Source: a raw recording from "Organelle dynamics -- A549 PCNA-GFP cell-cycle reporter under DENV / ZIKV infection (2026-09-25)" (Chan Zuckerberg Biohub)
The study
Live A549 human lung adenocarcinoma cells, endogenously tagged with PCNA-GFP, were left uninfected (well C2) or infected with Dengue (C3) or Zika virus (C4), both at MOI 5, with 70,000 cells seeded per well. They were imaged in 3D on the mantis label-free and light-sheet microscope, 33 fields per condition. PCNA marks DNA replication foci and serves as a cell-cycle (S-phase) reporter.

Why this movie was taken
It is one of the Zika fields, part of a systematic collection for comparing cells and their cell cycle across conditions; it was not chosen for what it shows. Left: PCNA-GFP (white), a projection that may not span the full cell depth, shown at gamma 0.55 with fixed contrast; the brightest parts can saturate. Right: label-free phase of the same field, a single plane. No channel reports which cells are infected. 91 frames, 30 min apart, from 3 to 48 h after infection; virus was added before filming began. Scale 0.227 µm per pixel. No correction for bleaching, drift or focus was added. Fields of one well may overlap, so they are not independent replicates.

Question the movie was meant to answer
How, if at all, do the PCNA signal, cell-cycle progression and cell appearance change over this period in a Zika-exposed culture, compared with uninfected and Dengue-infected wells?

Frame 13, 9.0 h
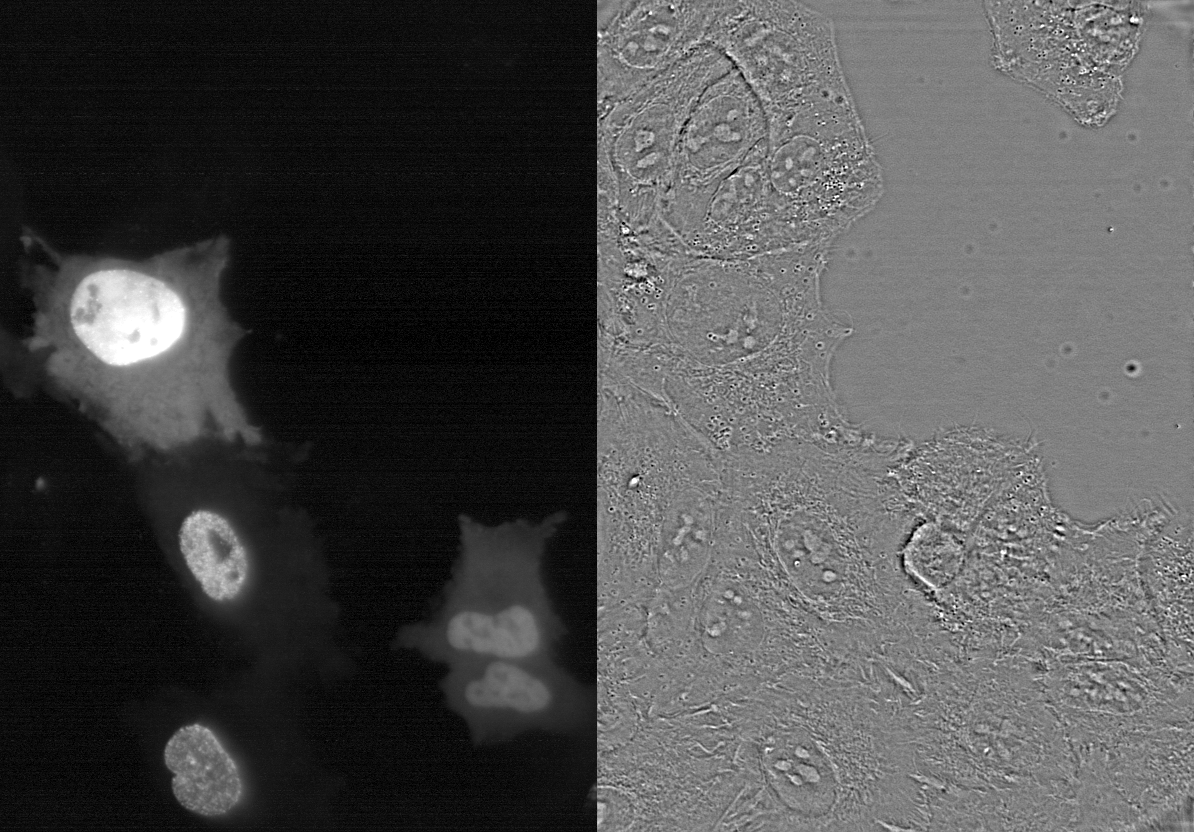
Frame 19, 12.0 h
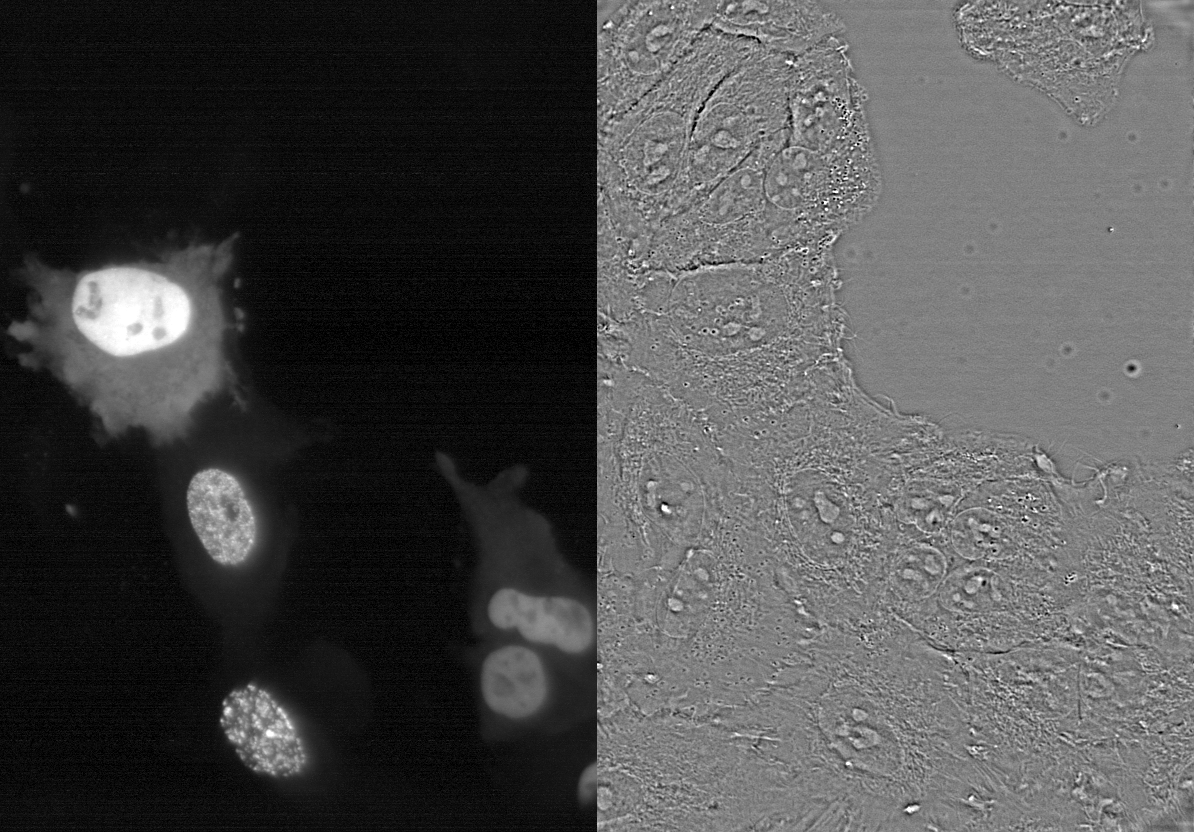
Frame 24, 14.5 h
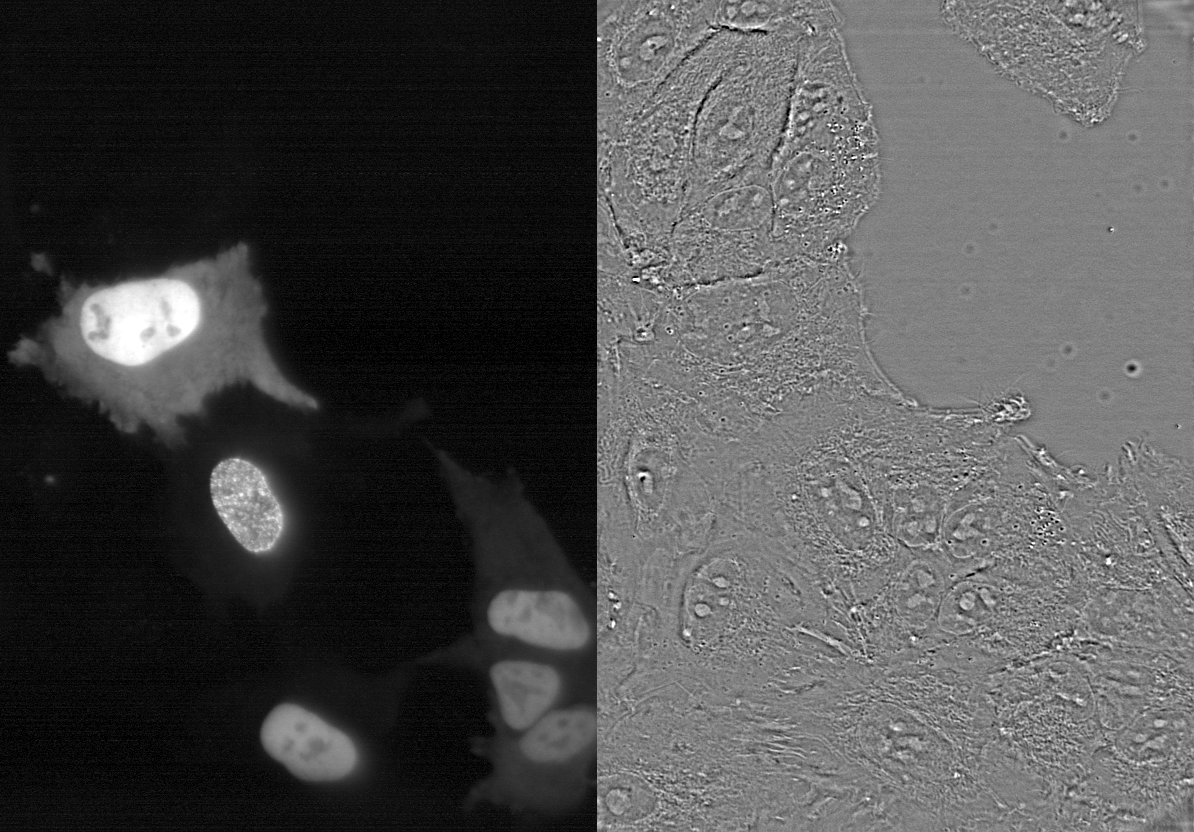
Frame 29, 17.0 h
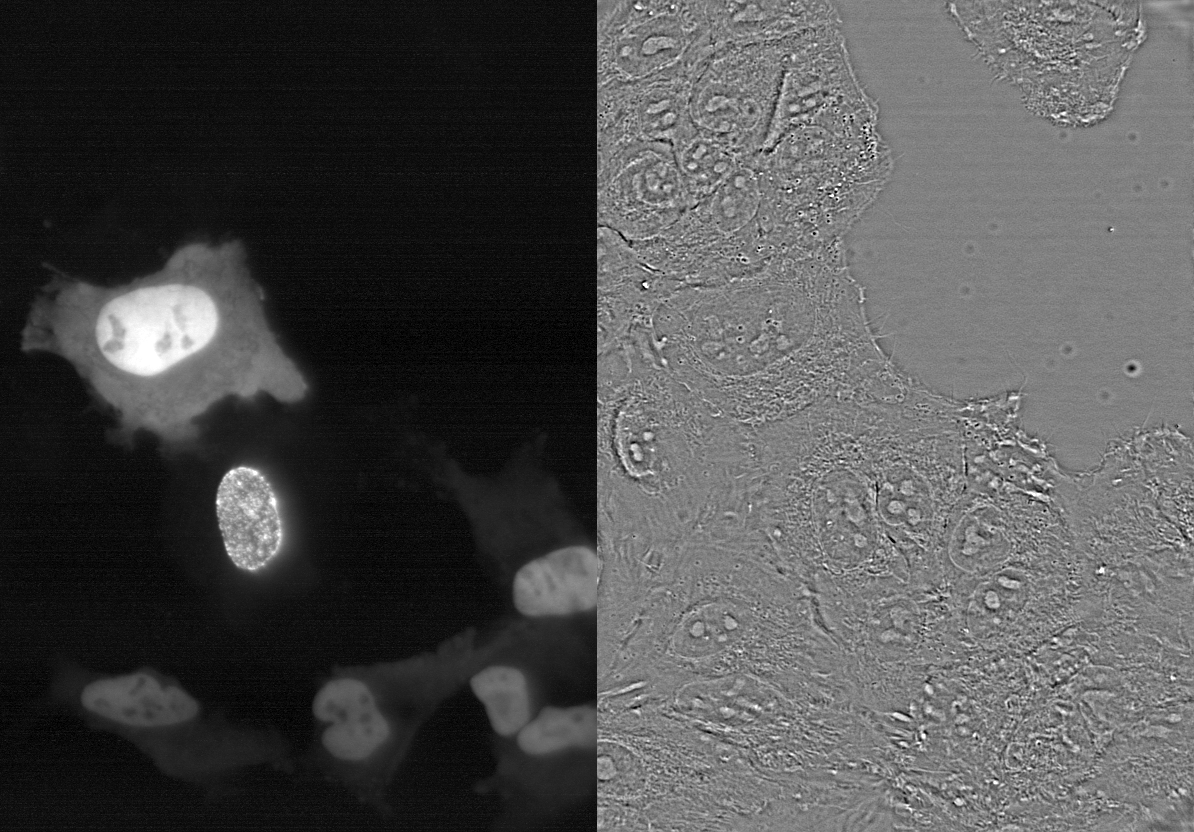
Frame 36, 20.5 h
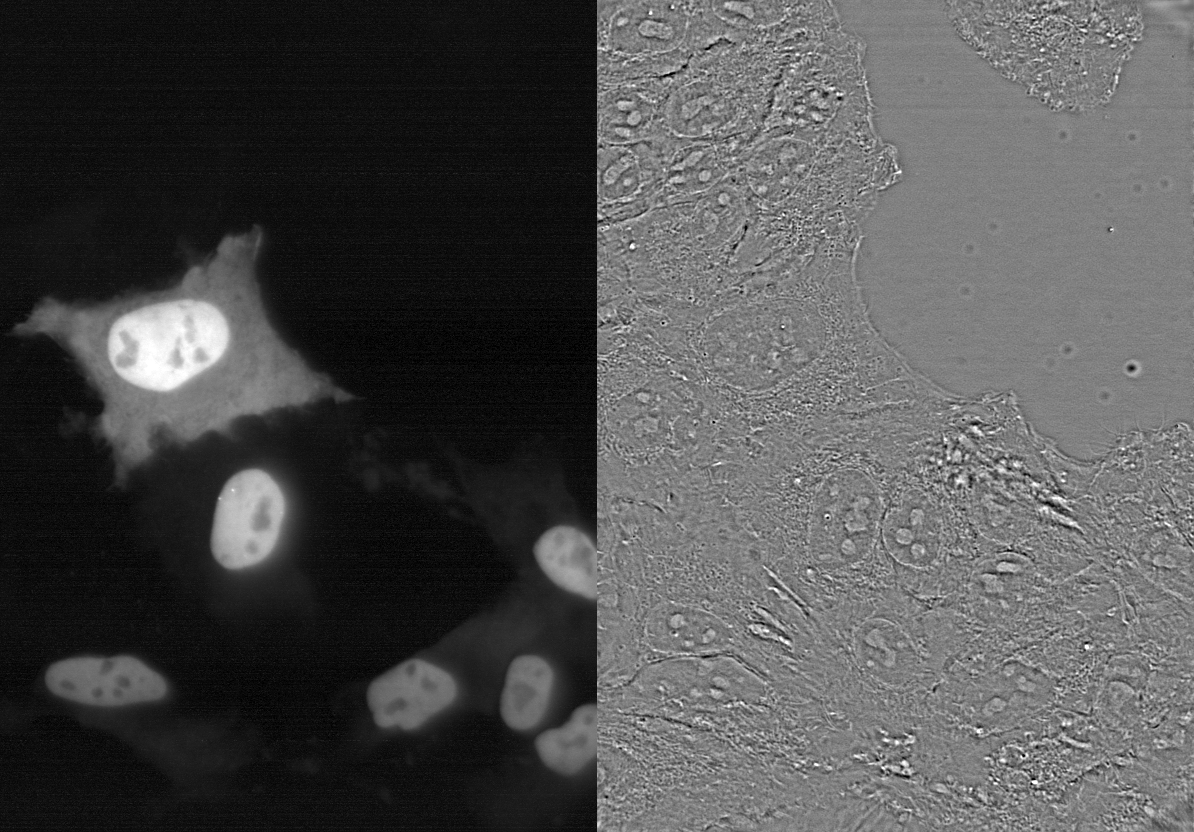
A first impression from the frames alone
No followed labelled daughter restarts replication, across three divisions between 8 and 22 h. Seen: daughters from divisions at about 8, 15.5 and 22 h show smooth nuclear PCNA without foci for as long as they can be followed, about 26 h for one, 28 h for another and 36 h for one clipped by the edge. Their mothers had visible S phases, and the fully recorded one was of normal length. Notes: many uninfected daughters restart in 4-10 h, but one uninfected pair did not for over 30 h. Inference: S phases and divisions already under way are completed, while the next G1-S decision is blocked. Whether that reflects virus, interferon, light dose or ordinary quiescence is open.

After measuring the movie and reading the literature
Zika-well daughter cells did not restart DNA copying
In one Zika-exposed field, none of six measured daughter cells from three divisions was seen to start copying DNA again during 11 to 37 hours of tracking, but some uninfected families behaved the same way, so an effect of the virus is not shown.

The causal claim was not testable here: nothing marks infected cells, no p21 or CDK2 signal exists, each condition is one well, and Dengue was not opened.

PCNA marks replication as bright nuclear foci, so a daughter that restarts DNA copying should turn speckled. In the main Zika field, 0 of 6 measured daughters from three divisions did so, in 275 nucleus-frames. A fourth division at the edge, missed by the first reader, was followed only about 9 h. The same measure found the mothers' S phases at similar brightness, so neither fading nor the projection as such explains the absence. The longest follow-up, about 37 h, is from a nucleus mostly touching the edge; the two best run 26.5 and 28 h. The one fully filmed mother S phase lasted 13.5 h, like uninfected cells.

Two other Zika fields agree but add little: one daughter followed for 16 h, one pair that died by 13 h, and one presumed pair. By hand count, 0 of 6 Zika pairs and 7 of 12 uninfected pairs restarted, the latter 4-11 h after division. Pairs within a field are not independent; by field the contrast is 0 of 3 against 3 of 3, two-sided exact 0.10. One uninfected field alone held three pairs that stayed smooth for 39, 21 and 17 h, and against that field the main movie is unremarkable. The first reader noted only one such exception.

The wider inference has to be narrowed. G1-S entry was not blocked across the Zika well: nuclei began replication at 6.5, 11 and 16 h. Their births were not filmed; if any was a recent daughter, it would contradict the claim. Cycles under way were not always completed: one entrant disintegrated with foci, a neighbour showed foci for about 20 h before dying, and a cell in field 0071 left S and was not seen to divide.

I slightly favour quiescence made commoner in the Zika well over ordinary variation, about 45 to 40 per cent. Finishing a cycle and then arresting daughters is known for nutrient stress and inherited DNA damage, and Zika is reported to arrest neural progenitors (abstracts only). The one paper I opened, on Zika in A549, returned no lineage analysis. The record has no paper.

The deciding test is time from mitosis to S, by lineage, over all 33 fields per condition with replicate wells, using the archive's tracks, viral antigen and p21 staining.

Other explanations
1. Ordinary quiescence or lineage/field variation, with no virus effect (about 40%). For: 0104 pairs smooth up to 39 h (23, 29, 31); field-level p only 0.10; spontaneous quiescence is described in abstracts (36). Against: 0/6 versus 7/12 pairs.
2. Well differences such as medium, density or plate position (about 5%; not separable with one well per arm).
3. Light dose alone (about 5%). Against: controls with the stated same timing restart, including second-generation 0354 pairs at f80-90 (27).
4. Detection failure from fading, focus, projection depth or clipping (under 5%). Against: positive controls at similar brightness (20, 31).
5. Informative censoring, overlapping all of these: restarting daughters may leave or die first. A2, B1 and C2 leave early; C1 and D2 have 26-28 h, beyond the control restart range of 4-11 h.

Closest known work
The only paper opened, and only by keyword passages: PMC9606669 (39). Same: Zika in A549, with cell death and interferon response. Differs: it is about DNA-PKcs; the returned passages have no cell-cycle lineage analysis. What is left as new is only the small lineage description here, without a demonstrated virus effect.
Not opened, abstracts only:
PMC10359942 (36): cells finish the current cycle under glucose withdrawal; stress begun in G1 gives mostly quiescent daughters, in S half. Same finish-then-arrest pattern; nutrient stress, no virus.
PMC5364389 (36): S-phase DNA damage in the mother raises p21 and arrests daughters in G1; no virus.
PMC8703172 (36): spontaneous G0 of varying duration in cancer cells, like the control non-restarters.
PMC5464964 (36): endogenous tagged PCNA as cycle and quiescence reporter, same method.
PMC5133962 (38): Zika activates p53 and causes cell-cycle arrest in neural progenitors; other cell type.
PMC9093132 (38): Zika causes unscheduled mitosis with DNA damage; different outcome.
PMC6104138 and PMC3360651 (35): G0/G1 arrest by a coxsackievirus, and by RSV matrix protein in A549.

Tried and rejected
Blanket G1-S block: rejected, S entries at 6.5, 11 and 16 h (31, 32). 'Cycles under way are completed': rejected by deaths with foci in 0223 and a cell in 0071 not seen to divide (14, 19, 32). Abnormal mother S length: not supported, 13.5 h for the one fully filmed.
Failures: first segmentation script returned nothing (15), replaced (20). Tracks for 0104 pair 1 returned 'none' (31) and its nuclei merged with cytoplasm in segmentation (34), so its 39 h rests on visual reading of a check. The 0223 presumed-sister track switched to the lower nucleus and ended at f22; the upper sister is visual, with merged-area readings of 0.15 at f60 and f70 (34). My earlier draft wrongly said it was tracked to f40; that track is a different cell. The 0354 second-pair tracks merged. Movie-wide textured fraction (34) was not used: it counts dead nuclei, and it does not separate the wells cleanly. Left-edge 0354 pair and pairs seen under 12 h without restart were excluded from the count. Folder other9 was present but not opened or used.

